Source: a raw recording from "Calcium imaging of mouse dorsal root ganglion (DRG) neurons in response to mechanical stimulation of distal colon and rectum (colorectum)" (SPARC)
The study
The authors image ganglia ex vivo, still connected to the colorectum, to characterise how colorectal sensory neurons respond to mechanical and chemical stimuli and where those neurons lie among the thoracolumbar and lumbosacral DRGs.

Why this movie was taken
It is one of many routine recordings and was not chosen for what it shows. It is the L1 DRG of mouse 20200630 (female, 25.9 weeks, saline group). VGLUT2 sensory neurons express GCaMP6f (brighter when calcium rises); widefield. The stimulus, read from the file name, is probably graded colorectal distension (15 to 60 mmHg); onset times are not recorded. Only a small share of a ganglion's neurons serve the colon. Top: fluorescence as deposited, reduced in size. Bottom: same field, aligned, each spot's rise over baseline relative to its surroundings (black none, white 4%), lightly smoothed; it hides field-wide changes, and focus shifts, movement or debris can light it up. Rings or crescents there during tissue shifts are probably dust. 175 frames over about 35 s (timed from this mouse's other recordings), one in 12 kept, so brief events can be missed. Scale not recorded.

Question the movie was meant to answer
Do any neurons in this ganglion change their calcium signal during the recording, and if so which, when and for how long?

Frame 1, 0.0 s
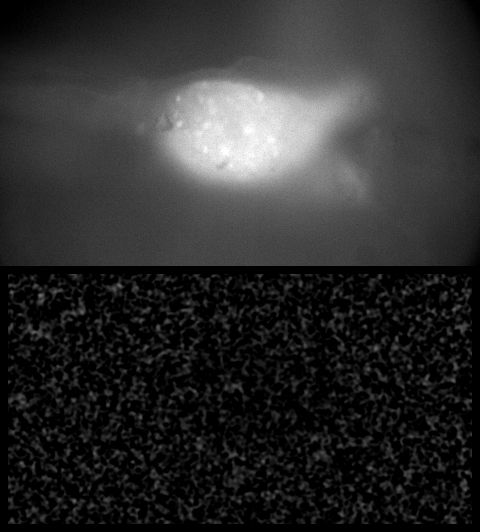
The L1 ganglion appears to be at rest, with no neuron yet raising its calcium above its surroundings: the rise map shows only fine speckle, no stronger over the ganglion than over the tissue around it. The ganglion is the oval swelling packed with sensory cell bodies. It tapers into two diverging bundles at one end and a dim strand at the other, presumably roots and spinal nerve, though the frame does not show which is which.

Each sensory neuron sends one branch to the periphery and another to the spinal cord. In colorectal afferents generally, wall stretch opens mechanosensitive channels in the endings, and spikes travel inward and can invade the soma. Voltage-gated calcium channels open there, and calcium binding brightens GCaMP6f. A spike burst should therefore light a single soma quickly, then fade over about a second or more as calcium is cleared.

A few dozen somata or fewer stand out against the diffuse glow of out-of-focus VGLUT2 neurons. Their brightness could reflect more indicator, higher resting calcium or a shallow position, so it does not mark them as active. The probable distension tests whether any belong to the colon's small share, perhaps recruiting more as pressure rises.

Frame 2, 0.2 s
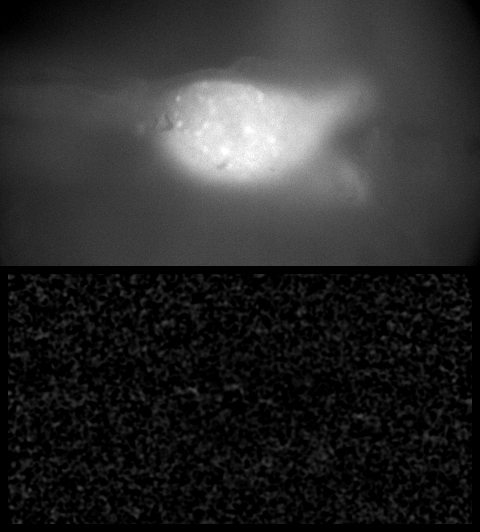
No neuron shows a convincing calcium rise in these first 0.2 s, so the ganglion still appears to be at rest. The rise map carries a few faint, flattened arcs, two over the ganglion and one near the diverging bundles, but none fills a round soma and they barely exceed the speckle. A firing sensory neuron should brighten across its whole cell body, because calcium entering through the membrane spreads through the cytoplasm, and GCaMP6f should then stay bright for longer than this interval.

The somata and bundles keep the same sharpness and position in both frames, so nothing here shows the tissue moving through focus, and the arcs are more likely dust on the optics than cells. Nothing shows that distension has begun either. A true response would have to persist at one soma in later frames.

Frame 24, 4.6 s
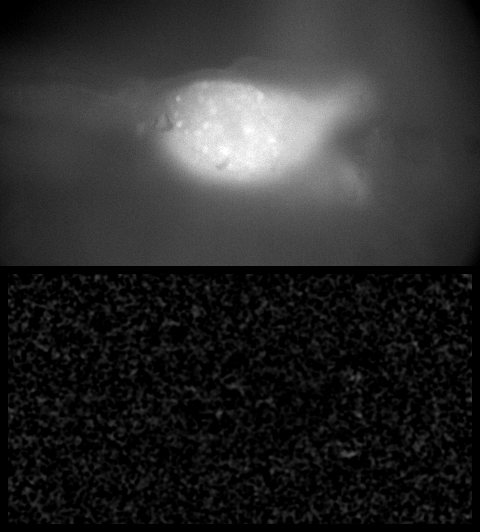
One sensory neuron near the middle of the ganglion fires strongly, and a second one, where the ganglion narrows toward the diverging bundles, probably fires briefly. The mid-ganglion soma begins to brighten by 0.8 s, peaks near 4% above its surroundings at 1.6 to 1.8 s and declines slowly, still about 2 to 2.5% at 4.0 s and near 1% at 4.6 s. In DRG somata GCaMP6f usually recovers from a single spike within 1 to 2 s [PMC6513768], so an elevation of about 4 s probably reflects repeated spikes, with voltage-gated entry outpacing pumps and mitochondria until firing slowed.

The second soma shows a compact spot at 2.2 to 2.6 s that is gone by 3.0 s, as one or a few spikes would produce; a single occurrence leaves it provisional.

The ganglion keeps its position until about 4.5 s, so movement does not explain either rise, and nothing yet shows the colon being stretched. The activity may be spontaneous. A streak appearing along one bundle by 4.6 s more likely marks a slight shift than axonal firing.

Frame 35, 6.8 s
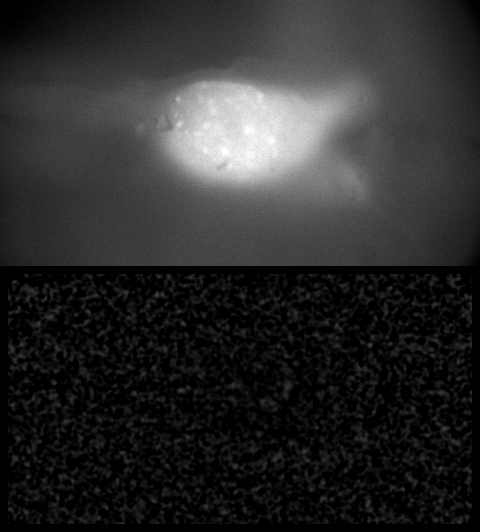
The mid-ganglion neuron fires again, and the neuron in the part narrowing toward the bundles fires twice. The mid-ganglion soma, not yet back to rest, brightens from 5.0 s, peaks near 2% at 5.2 to 5.4 s and is gone by about 6.0 s; renewed spikes would reopen calcium channels before the first load was fully cleared. The second soma brightens at 5.2 s and again at 6.2 s, each time for about half a second and at the site of its 2.4 s rise. Return to one fixed, round site makes it a probable neuron giving small calcium transients, each perhaps one or a few spikes.

The whole ganglion also shifts slightly from about 5 s, and the streak along one bundle strengthens. A shift shared by all the cells would not light two separate somata on different time courses, so it is a poor explanation for the spots. It may be the first pressure step pulling on the tissue: a second recording of this ganglion jumps at about 4.7 s, and a published version of this preparation stretches the colorectum in 5 s steps [PMC6513768]. The mid-ganglion cell had already fired before this, however, so its activity did not begin with stretch.

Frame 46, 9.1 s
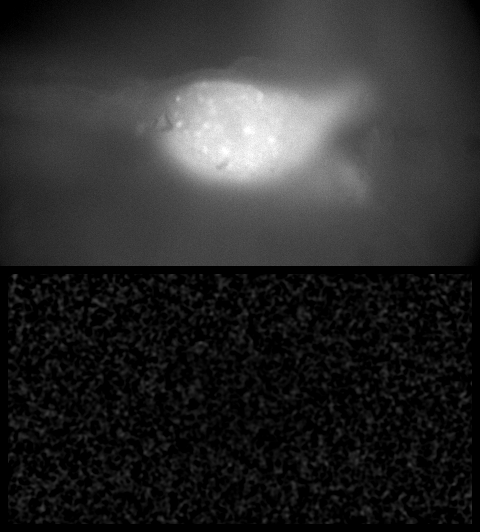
The neuron in the part narrowing toward the bundles fires again, while the mid-ganglion neuron is quiet. The narrowing-region soma brightens at 7.6 s, is clearest at 7.8 s and returns to the speckle by about 8.4 to 8.6 s, at the same place as before. A small rise with a fast onset and a loss within about half a second suits one or a few spikes admitting a little calcium that pumps soon remove. Its rises now recur every one to three seconds, so this cell looks intermittently active rather than silent.

The mid-ganglion soma stays at its resting level through 9.1 s, so its earlier firing has stopped.

No soma holds its calcium up, but this does not exclude a held distension. L1 neurons reach the colon through the splanchnic nerves, and splanchnic muscular afferents adapt faster to maintained distension than pelvic ones [PMC6288476]. A low first pressure could also lie below threshold for most of them, and glow from deeper neurons would dilute isolated spikes.

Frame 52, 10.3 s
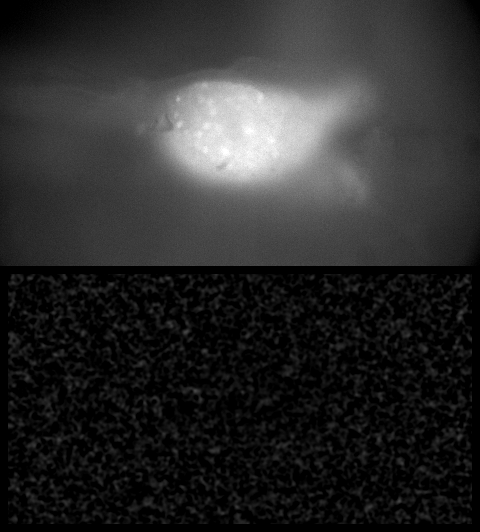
The neuron in the part of the ganglion that narrows toward the diverging bundles fires once more. Its compact spot appears faintly at 9.1 s, is strongest at 9.3 to 9.5 s, fades through 9.7 and 9.9 s and is gone by 10.1 to 10.3 s. The site is the one that brightened at 2.4, 5.2, 6.2 and 7.8 s, and the quick rise with a slightly slower fall fits calcium entry during one or a few spikes followed by clearance. Movement or debris would not keep returning to one round spot.

At about 9.7 s, after this rise had peaked, the ganglion shifts abruptly, roughly 5 s after its earlier displacement. That interval matches the 5 s pressure steps used in a published version of this preparation [PMC6513768], so the shift may mark a first step being released. The flattened arcs among the somata near the single-strand end at 9.9 to 10.3 s probably come from dust on the optics against the shifted tissue. The somata stay as sharp as before.

The mid-ganglion neuron remains at rest.

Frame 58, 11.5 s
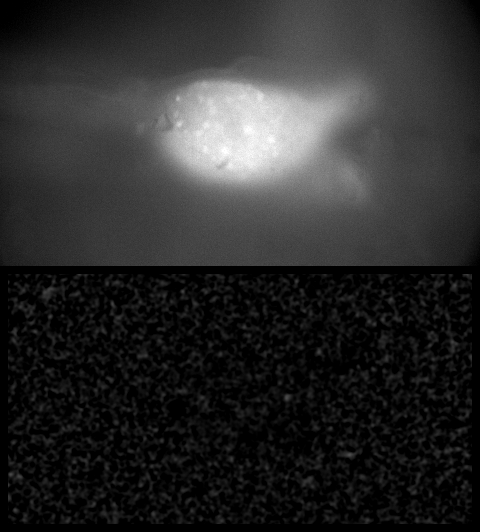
The ganglion is quiet until about 11.3 s, when the neuron in the part narrowing toward the diverging bundles begins another calcium rise. Its spot is absent from 10.3 to 11.1 s, faint at 11.3 s and distinct at 11.5 s, in the same place as its earlier rises, so renewed spiking is more likely than noise. Channel opening during a few spikes can brighten GCaMP6f within a frame or two.

The ganglion shifts at about 11.2 to 11.3 s, about 1.5 s after its previous shift, and the streak along one bundle returns as the flattened arcs near the single-strand end fade. This could be a second pressure step beginning. If so, the cell fired within about 0.3 s of it, but it has also fired at times with no such shift, so one coincidence does not show that stretch drove it.

The mid-ganglion neuron stays at rest.

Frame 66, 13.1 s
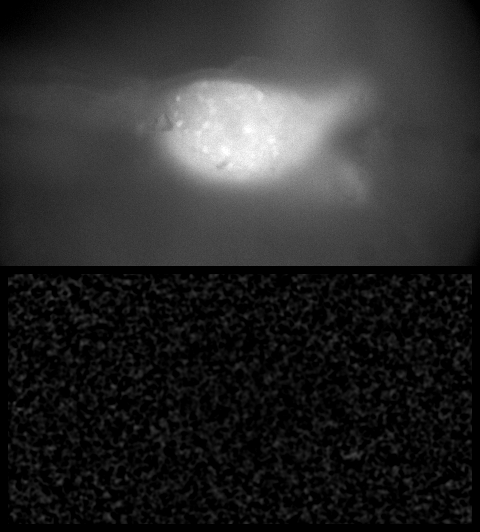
The neuron in the part of the ganglion that narrows toward the diverging bundles completes a brief calcium transient. Its spot peaks at 11.7 s, fades at 11.9 and 12.1 s and is within the speckle by about 12.3 to 12.5 s. The decline over about half a second resembles its earlier transients and fits one or a few spikes followed by clearance.

The streak along one bundle outlasts the spot, weakening and changing shape but still visible at 13.1 s, and the ganglion keeps the position it took at about 11.3 s. The streak therefore marks the held displacement rather than axonal calcium.

If this displacement is a held pressure step, it is not keeping either known neuron active: the mid-ganglion soma is at baseline and the narrowing-region cell is silent from about 12.5 to 13.1 s. That fits an onset response that adapts, or spontaneous firing that happened to fall at the start of the step; through 13.1 s no neuron fires steadily and none are recruited together.

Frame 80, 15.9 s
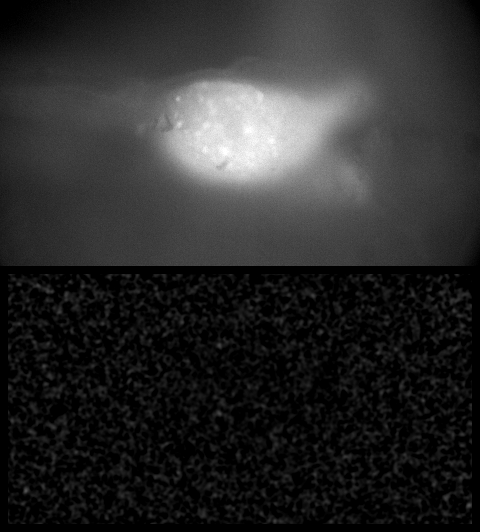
The neuron in the part narrowing toward the bundles produces its largest and longest calcium rise so far. Its spot is absent at 14.1 s, distinct by 14.5 s, strongest at 15.1 to 15.3 s at roughly 2 to 3% above its surroundings, weaker at 15.5 s and nearly gone by 15.9 s. A climb lasting about 0.6 s is slower than its usual jump within a frame or two, so two or more spikes probably summed before pumps and mitochondria caught up. The spot coincides with the earlier rises, so this is probably the same cell.

As it fades, the mid-ganglion soma brightens faintly, reaching about 1% at 15.7 s, at the site of its first transient; a few spikes may have returned there.

The ganglion keeps its displaced position meanwhile, so a sudden shift explains neither rise. A diffuse patch over one bundle at 13.5 s and a spot in the gap between the bundles at 15.5 s fill no soma. If the displacement is a held pressure step, both cells fired late in it, several seconds after it began, which is not what a simple onset response predicts.

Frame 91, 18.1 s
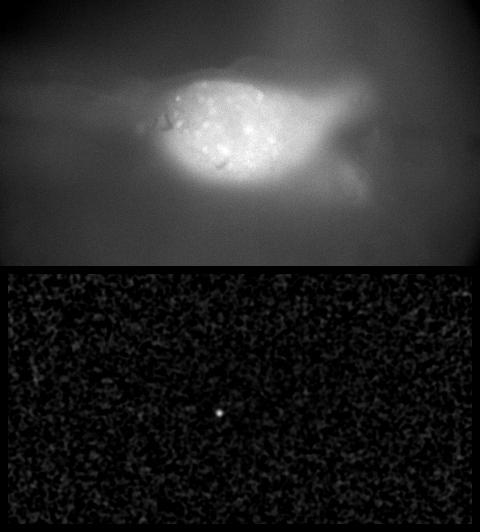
The mid-ganglion neuron begins a second long calcium rise. Its faint signal at 15.9 s fades by 16.3 s, then the soma brightens from 16.5 s and climbs to nearly 3% by 18.1 s, still below the 4% peak of its first transient and possibly not yet at its own. The spot lies exactly where that first transient did, so this is almost certainly the same cell. A climb of about 1.6 s is too slow for a single spike; the neuron is probably firing repeatedly, each spike adding calcium faster than pumps and mitochondria remove it.

The cell in the part narrowing toward the bundles also gives a brief rise at 17.1 to 17.3 s, about 0.4 s long and in its usual place.

The ganglion shifts back at about 16.1 s and away again at about 17.5 s, plausibly the end of one pressure step and the start of the next. The mid-ganglion rise starts between the two, about a second before the second shift, so that step did not trigger it, although stretch could be adding to it now.

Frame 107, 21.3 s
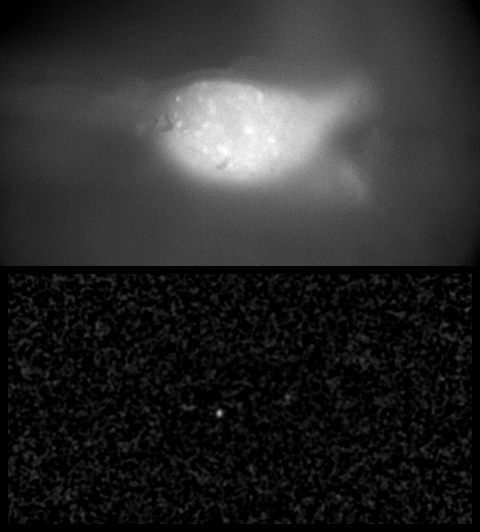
The mid-ganglion neuron keeps firing, unevenly, while two other sites give brief calcium rises. Its signal is near 3% through 19.1 s, falls to about 0.5 to 1% at 19.9 to 20.1 s, recovers sharply by 20.3 to 20.5 s and stays strong to 21.3 s. The dip probably reflects a pause in spiking, when pumps cleared calcium, before renewed spikes reopened voltage-gated channels. The ganglion makes no abrupt shift during it, so movement is unlikely to have caused it.

The cell in the part narrowing toward the bundles fires at about 19.5 s and again at 21.1 s. A third site, between the first two along the ganglion but nearer its opposite long edge, brightens at 20.1 to 20.3 s and fades by 20.7 s. It is compact and away from the dust arcs, so it may be another neuron, but one rise is weak evidence.

If the tissue displacement since 17.5 s marks held distension, the mid-ganglion cell is active during it but pauses in its middle. A steady response to held stretch would not predict that gap; burst firing of central or peripheral origin would.

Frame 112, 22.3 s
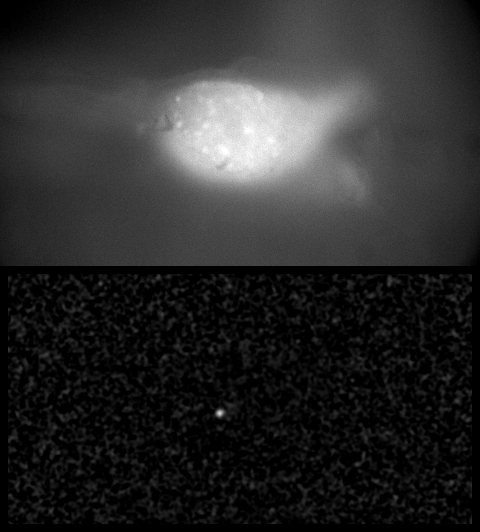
The mid-ganglion neuron holds its calcium high throughout this second, so it is probably still firing, now more evenly than around the 19.9 s dip. Its spot is bright in every sampled frame and strengthens from 21.3 to about 21.9 s, then levels off near 3% to 22.3 s. A plateau suggests that calcium entry with each spike roughly balances removal by pumps and mitochondria, although slow clearance between spikes would help to smooth it. The rise has now lasted about 5.8 s, apart from that dip, longer than the first transient.

The narrowing-region cell is only recovering from its 21.1 s rise, which fades into the speckle by about 21.7 s, so it does not share this plateau. Faint streaks beside the mid-ganglion soma fill no cell body and are probably dust.

Tonic firing while the tissue stays displaced would suit a colonic afferent under held stretch. Ongoing spontaneous discharge would look the same, and this cell also fired before any displacement.

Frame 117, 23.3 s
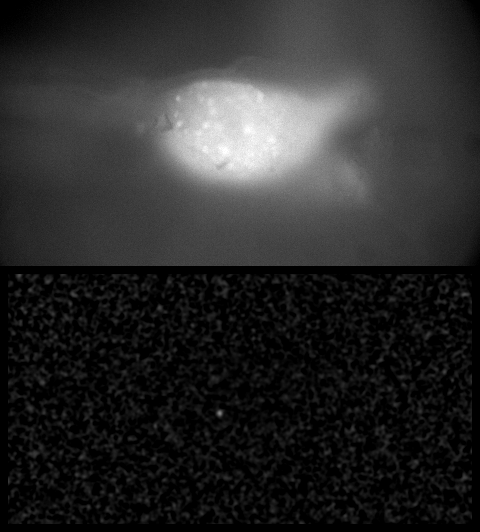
The mid-ganglion neuron has probably slowed or stopped firing, and its calcium is now being cleared. Its rise strengthens slightly to about 3.5% at 22.5 to 22.7 s, then falls through each later sampled frame to roughly half by 23.3 s, without the spot moving. A loss of this size in about 0.6 s resembles the 19.9 s dip and fits pumps and mitochondria outpacing reduced calcium entry.

The ganglion steps back toward its earlier position at about 22.5 to 22.7 s, roughly 5 s after it was displaced, so a pressure step may have just been released. The shift takes a frame or two, whereas the soma fades over several, so the fall looks like clearance rather than movement. Loss of stretch could have removed the cell's drive, but its rise had started before that step, and its 19.9 s pause came without a release.

The neuron in the part narrowing toward the bundles fires briefly as well: its spot is distinct at 22.7 s, clearest at 22.9 s and gone by about 23.5 s, in its usual place. It fires as the tissue is released, not only while it is displaced.

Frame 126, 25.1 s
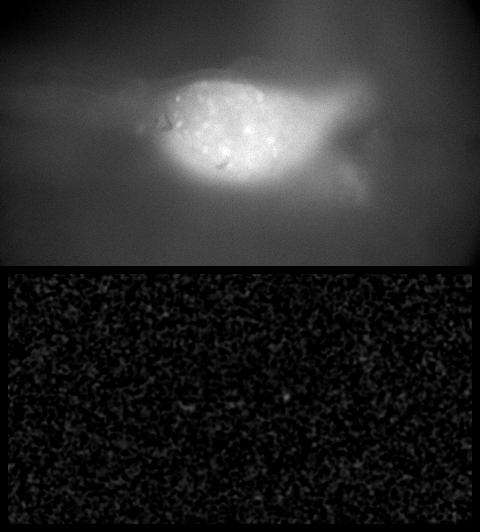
The mid-ganglion neuron was only pausing: it regains calcium, then falls silent, probably ending a response of about 8 s. Its spot is weakest at 23.5 s, peaks at 23.9 s at just over 2%, fades through 24.5 s and is near baseline by 24.9 to 25.1 s. Repeated dips and recoveries fit spike bursts separated by pauses, with pumps and mitochondria clearing calcium each time entry slows.

This last burst comes while the tissue is back near its released position, and the decline starts about when the ganglion is displaced again, at about 24.1 to 24.2 s, by the largest shift so far. If that shift is a higher pressure step, the cell falls silent just when a distension-encoding afferent should fire harder. The flattened arcs beside the soma from 24.5 s are probably dust against the moved tissue; the spot itself fades gradually and does not slide.

The neuron in the part narrowing toward the bundles fires at 24.1 to 24.5 s and again from about 24.9 to 25.1 s, at its usual site. It may be responding to the new displacement, or continuing its intermittent firing.

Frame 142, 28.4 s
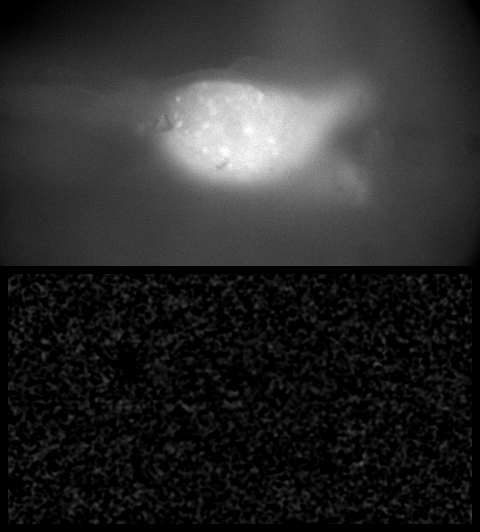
The neuron in the part narrowing toward the bundles fires repeatedly, while the mid-ganglion neuron stays quiet. The narrowing-region soma brightens at about 25.2, 26.1 and 27.3 s, with partial fading between, then returns to baseline by about 28.0 s. Each rise stays at the same round site and lasts roughly half a second to a second, so small spike clusters or single spikes about 1 s apart are the likely cause. GCaMP6f in DRG somata can resolve single spikes at such intervals [PMC6513768]. These are its closest-spaced rises so far.

The ganglion keeps the displaced position it took at about 24.2 s throughout, and the marks along the bundles and the flattened arcs stay on with it, so they reflect the displacement and do not explain repeated flashes of one soma.

If the displacement is held distension, this cell could be coding it with sparse spikes, but it fires at nearly the same rate at other times. The mid-ganglion cell shows only speckle, so its roughly 8 s response has ended and it does not follow this stretch. No soma holds a rise.

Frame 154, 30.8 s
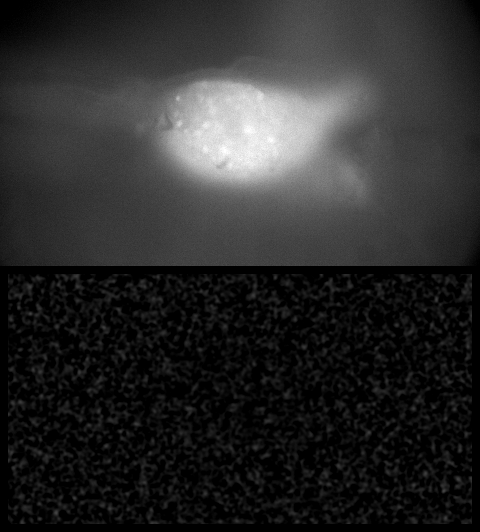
The neuron in the part narrowing toward the bundles fires a brief burst, its strongest calcium rise yet. Its compact spot is absent at 29.2 s, visible by 29.4 to 29.6 s, strongest at 29.8 to 30.0 s at about 3%, weaker at 30.4 s and still faintly present at 30.8 s, without moving. Two or more closely spaced spikes probably summed, with pumps and mitochondria then clearing the calcium over about a second. It lies at the site of all this cell's earlier rises.

The ganglion returns from its displaced position at about 29.3 s, some 5 s after taking it up, and the flattened arcs fade at the same moment. The burst starts within a frame or two of that return. Release of a pressure step might have excited the ending as the wall recoiled, but a similar burst near 15 s came without a release, so chance is as likely. The soma keeps brightening after the shift is over, which argues against movement as its cause.

The mid-ganglion neuron stays silent, so the two cells do not follow a common drive.

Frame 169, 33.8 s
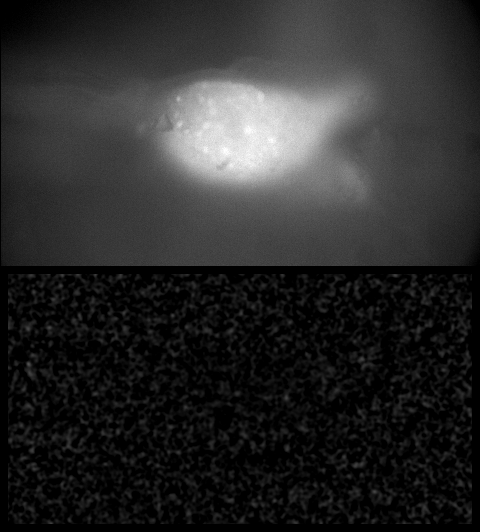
The ganglion is mostly quiet, then two sites fire briefly in turn. From 31 to 32.8 s no soma shows a convincing rise. The third site, between the other two along the ganglion and nearer the long edge, brightens at 33.0 to 33.2 s and fades by 33.6 s. It last did so at 20.1 to 20.3 s, and its return to one place makes a neuron with rare spikes more plausible. The cell in the part narrowing toward the bundles follows, visible at 33.4 s, clearest at 33.6 s and fading at 33.8 s, as in its earlier small transients.

The ganglion stays near its released position with no abrupt shift, so neither rise needs stretch to explain it; diffuse marks over one bundle fill no soma.

The mid-ganglion neuron has stayed silent since about 25 s, so its 8 s response has ended. It remains the only prolonged responder, and the narrowing-region cell is an intermittent one that keeps firing after the tissue was released. Such sparse, unsynchronised activity looks more spontaneous than graded by distension.

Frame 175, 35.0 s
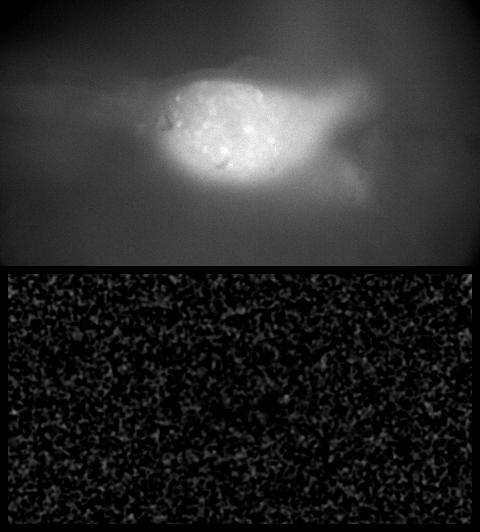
The rarely active third site and the narrowing-region neuron each produce a brief calcium rise just before the recording ends. The third site, between the other two along the ganglion and nearer the long edge, is faint at 34.2 s, clear at 34.4 s, strongest at 34.6 s, weaker at 34.8 s and fading at 35.0 s. It lies well away from the prolonged mid-ganglion responder, which stays at baseline, and matches the place that brightened at about 20.2 and 33.1 s. A third appearance there makes it a probable neuron firing a few spikes.

The cell in the part narrowing toward the bundles brightens from 34.6 s, and its spot is still present at 35.0 s, though the final frame's speckle is stronger everywhere. Diffuse marks over the bundles fill no soma.

Overall, one neuron had two long responses, of about 5 and 8 s, a second fired small transients throughout, and a third fired rarely. None grew with successive displacements of the tissue, so graded recruitment by distension is not shown.

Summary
Sensory neurons of the L1 ganglion carry signals from the body to the spinal cord. Spikes from a peripheral ending can invade the soma, open voltage-gated calcium channels and brighten GCaMP6f until pumps and mitochondria clear the calcium.

Most of the ganglion showed no detectable change. One mid-ganglion neuron had two long responses. It rose from about 0.8 s, peaked near 4% at 1.6 to 1.8 s, had a second peak at 5.4 s and was quiet by 6 s. After a faint rise at 15.7 s it climbed again from 16.5 s, stayed near 3% with dips at 19.9 and 23.5 s, and ended by about 25 s. Uneven, burst-like firing fits this best. A second neuron, where the ganglion narrows toward the two bundles, gave about 18 small rises from 2.4 s to the end, each about half a second to a second and a half long; the largest were at 15.1 and 30.0 s. A third site, nearer one long edge, brightened at about 20.2, 33.1 and 34.6 s.

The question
Largely answered. The mid-ganglion neuron changed its calcium from about 0.8 to 6 s and 16.5 to 25 s; the frames at 1.8 and 18.1 s show it as one compact spot in the same place, missing at 0.0, 9.1, 25.1 and 35.0 s. The narrowing-region cell was intermittently active throughout (for example 7.8, 14.9, 22.9, 30.0 s). The third site is a probable rare responder. No ganglion-wide rise was seen, only slow dimming; one-in-twelve sampling can miss brief events.

Stimulus times are not recorded, but the ganglion shifts in steps at about 11.3 to 16.1, 17.5 to 22.5 and 24.1 to 29.3 s, with a weaker one from about 5 to 9.7 s. A second recording of this ganglion shifts at nearly the same times, and four 5 s pressure steps are the published protocol for this kind of preparation [PMC6513768], so these are probably the distension steps. On that inferred timing, no neuron gave a graded response. The mid-ganglion cell fired before the first step, began its second response a second before the third, and was silent through nearly all of the fourth. The narrowing-region cell gave about 12 rises in 20 s of displacement and 6 in the other 15 s, too few to show an effect.

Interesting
1. The mid-ganglion neuron fires in long bursts that do not track the probable pressure steps, and its site stayed silent in the second recording of this ganglion. It could be spontaneously bursting, driven by colonic contractions, or serve another organ. I am fairly sure of the mismatch, less of its cause; a small focus difference could hide the cell in the second recording. A no-stimulus control with pressure logged would test this.

2. The narrowing-region neuron fires small, similar transients at irregular intervals of about 1 to 4 s, and its site is also active in the second recording. In DRG somata GCaMP6f can resolve single spikes up to 4 Hz [PMC6513768], so many of these may be single spikes of an ongoing discharge. I am fairly confident of the repeated activity, only moderately of the spike count. Analysing every frame, or recording spikes from the same soma, would settle it.

3. None of the active sites coincides clearly with a conspicuously bright soma in the raw image. Resting brightness may therefore be a poor guide to activity, or these cells may lie deeper. Confidence is low, given the widefield glow. Confocal or two-photon imaging, with retrograde tracer in the colon, would show depth, identity and target.

